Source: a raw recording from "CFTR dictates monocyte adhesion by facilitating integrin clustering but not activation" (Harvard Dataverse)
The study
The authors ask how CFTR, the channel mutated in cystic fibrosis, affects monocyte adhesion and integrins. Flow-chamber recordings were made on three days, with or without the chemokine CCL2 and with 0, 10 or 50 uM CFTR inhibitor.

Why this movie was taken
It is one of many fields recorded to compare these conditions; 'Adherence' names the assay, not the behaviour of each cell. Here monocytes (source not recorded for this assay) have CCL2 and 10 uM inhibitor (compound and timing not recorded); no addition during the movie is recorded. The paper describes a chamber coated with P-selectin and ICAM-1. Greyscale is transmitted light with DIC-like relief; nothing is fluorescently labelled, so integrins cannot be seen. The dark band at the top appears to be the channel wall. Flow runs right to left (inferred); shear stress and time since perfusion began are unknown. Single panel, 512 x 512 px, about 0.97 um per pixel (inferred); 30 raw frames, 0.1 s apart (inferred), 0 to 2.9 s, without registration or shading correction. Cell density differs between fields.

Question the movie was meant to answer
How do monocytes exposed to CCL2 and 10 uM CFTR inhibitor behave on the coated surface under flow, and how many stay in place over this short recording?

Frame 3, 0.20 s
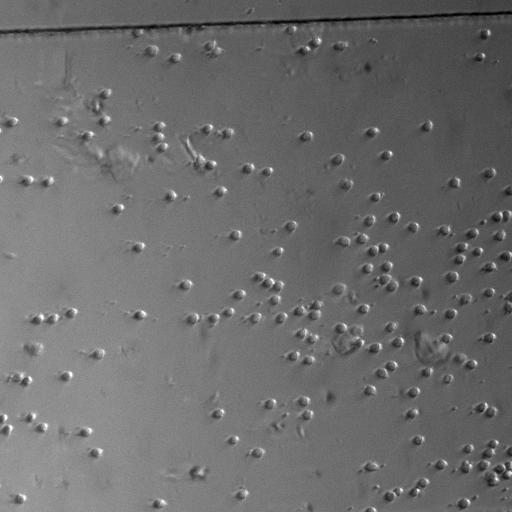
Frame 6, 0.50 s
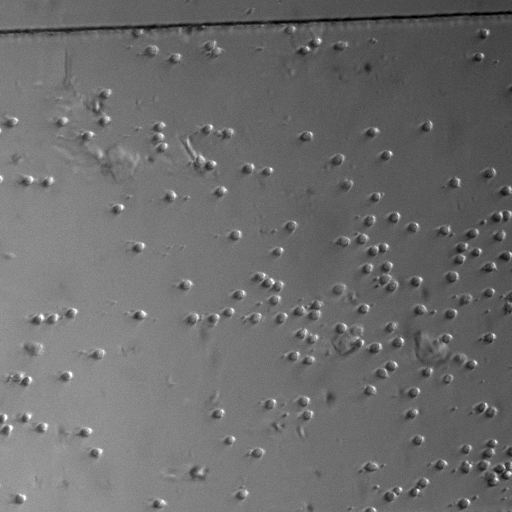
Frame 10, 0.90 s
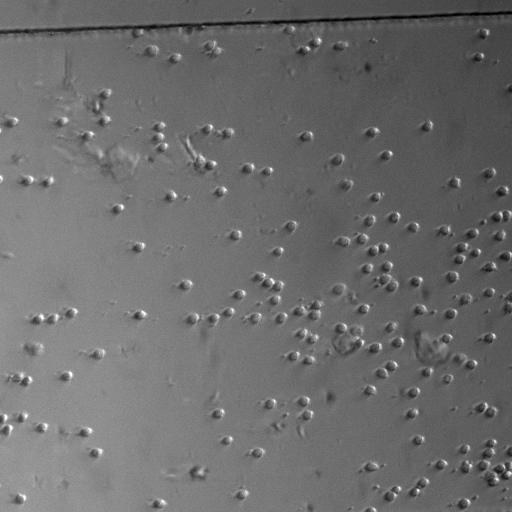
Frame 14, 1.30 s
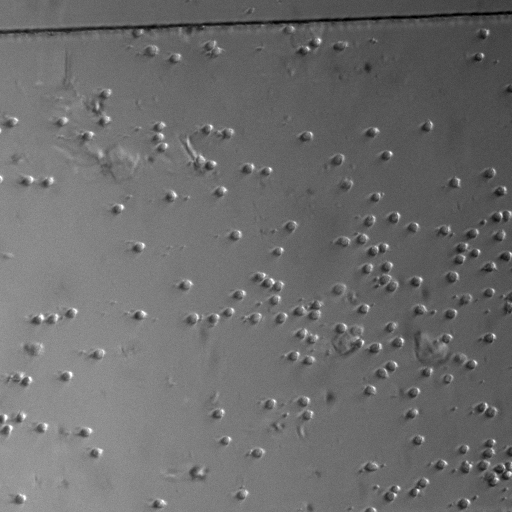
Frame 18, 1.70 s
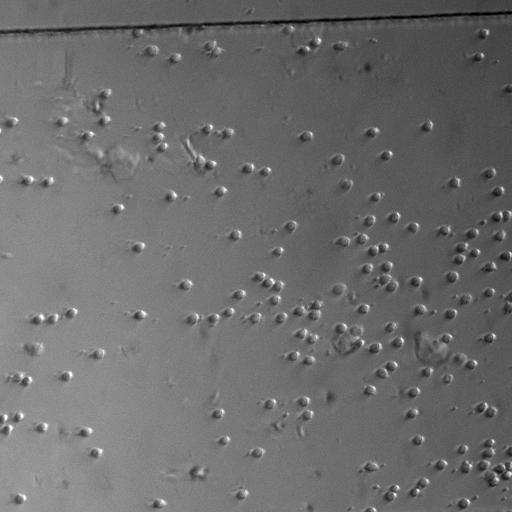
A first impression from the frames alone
Separated creepers surge, slow and recover in step. Frames: the main movers rise together from about 5 to 12 to 17 µm/s by 0.5 s, slow to about 4 µm/s near 1.3 s and rise again near 1.7 to 2.1 s, as measured in the notes. Known: selectin rolling is stepwise because single bonds fail at random in each cell. Inference: common-mode speed means these cells follow a shared flow change, as loosely held bodies would, and the moving population acts as an internal flow meter. Irregular frame intervals could mimic this.

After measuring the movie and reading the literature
Loose monocytes drift together with faltering flow
About half of the few monocytes that move in this recording speed up and slow down together, most likely because the liquid in the chamber is moving slowly and unsteadily and carries them along, rather than each cell rolling at its own pace.

What could not be tested comes first: frame times, the pump record and a clear flow tracer in this field do not exist, and the source paper could not be read.

Most monocytes here stay put and about a dozen creep downstream. The first reader said the creepers surge, slow and recover together. That holds for part of them. Fifty stuck cells give a noise of 0.25 um/s with no common motion, while the two fastest movers rise from about 4 to 14-17 um/s by 0.4 s and fall to about 3 near 1.0-1.3 s. Across 12 distinct movers mean pairwise correlation is 0.31 (shifted-null 95% limit 0.06), and 6 of 12 follow the others with r above 0.5. A weaker second rise at 1.6-2.0 s is shared by six selected movers (r 0.45, null limit 0.14; single pairs 0.03-0.82). Against full synchrony, one cell starts after 0.8 s, another at 1.8 s, and two stop. So attachments still decide when a cell can follow.

Irregular frame timing would scale all movers alike. Some triple, some stay still and a nearly stuck cell moves slightly back. That makes timing unlikely, not impossible.

Sister movies suggest the drive. In two further fields of the same CCL2 plus 10 uM run, 6 of 7 movers each follow the rest (r 0.64 in both). In one of them a single faint carried speck follows the mean cell speed with unsmoothed r 0.95 (best shifted value 0.80) at about 13.5 um/s. In a third field, four specks drift mostly at 25-90 um/s and fluctuate together (r 0.60-0.95), but its four distinct cells do not synchronise. In the two no-CCL2 fields opened, 44 and 61 movers are independent (r 0.01, 0.00), and fast streaks, roughly mm/s, give 11 and 10 strong hits; the main movie and the two synchronous fields give none. Faint streaks would be missed, and an emptied suspension would also give none.

The simplest reading is slow, unsteady flow carrying loosely held cells. It is inferred for this field, its cause is unknown, and it concerns four fields of one run on one day, so no effect of CCL2 or inhibitor follows. Unsteady low-rate pump flow is well known (PMC7231304); individual microjumps are known in rolling neutrophils (PMC4928115).

The practical caution is narrow: before staying in place in this run is compared with other conditions, the flow during filming should be checked. Nothing here bears on CFTR or integrins.

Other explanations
1. Irregular frame intervals (about 8%). A single timing factor scales every mover equally, yet y417 rises about 3-fold while y170 stays at 0, y33 goes 0 to 4.5 to about 0 um/s, and y195 goes forward 0.2 um then back 0.6 um. But one common factor explains 92% of raw variance in eight movers (dominated by the fast cells), so some timing error cannot be excluded without timestamps.
2. Stage, focus or tracking artefact (<2%): controls have no common motion.
3. Chance agreement of independent stepwise rolling (about 1%): see null and NA subsamples.
4. A biological signal coupling cells (about 1%): specks share the fluctuation in sister fields.
5. Flow equally strong and unsteady in all conditions, but buffered by selectin bonds in no-CCL2 cells (about 10%). NA flow steadiness was not measured. Specks at 14-90 um/s versus streaks in the mm/s range argue against equal flow, but heights are unknown and specks could be close to or touching the surface.

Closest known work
Nearest opened: PMC7231304 (passages). Syringe-pump flow is commonly unstable from stepper-motor vibration, especially at low rate. Same: unsteady slow flow. Differs: no leukocytes, and the pump here is unknown. What is left as new is only that the effect appears in these monocyte fields and shows up as in-step creeping.
PMC4928115 (opened, passages): tether breaks give individual rolling neutrophils forward microjumps; shear calibrated from bead streaks. Same: cell-specific steps as the contrast, and streaks as flow meter. Differs: no shared speed changes in the passages read.
PMC13685610 (opened, passages): same group's follow-up on actin cortex and clustering; no flow-chamber procedure or pulsation in the passages read.
PMC3281875 (not opened; abstract opening): micro-PIV around adherent cells; related method only.
The searches returned no paper on in-phase creeping of leukocytes as a sign of slow flow; they cover titles and abstracts of open papers only.

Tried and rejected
First tracker gave no output; replaced by gradient-based alignment. Elastic leaning of stuck cells with the pulse: none as a group (19 'wobbly' cells, mean r 0.01); only y195 is suggestive (r 0.52, rank 2 of 29). Faint speck y255 in the main movie: r 0.38, rank 2 of 29, so not a usable tracer. Rotation: appearance too constant even in no-CCL2 cells (first/last match 0.98), so rolling and sliding cannot be told apart. Global texture correlation for flow speed was uninformative. First streak counter was contaminated by edge hits; replaced by one tested with injected streaks. First speck correlations were smoothed (0.82-0.99); unsmoothed values (0.60-0.95) now replace them. Processing: all raw frames are shown with one linear contrast and no averaging or projection; the tracker averages its template over neighbouring frames, but the same tracker gives no synchrony in 44 and 61 NA movers. The 3 s excerpt shows only about two surges, so periodicity cannot be judged. NA field 6 and the 50 uM movie were not opened (limit of five).

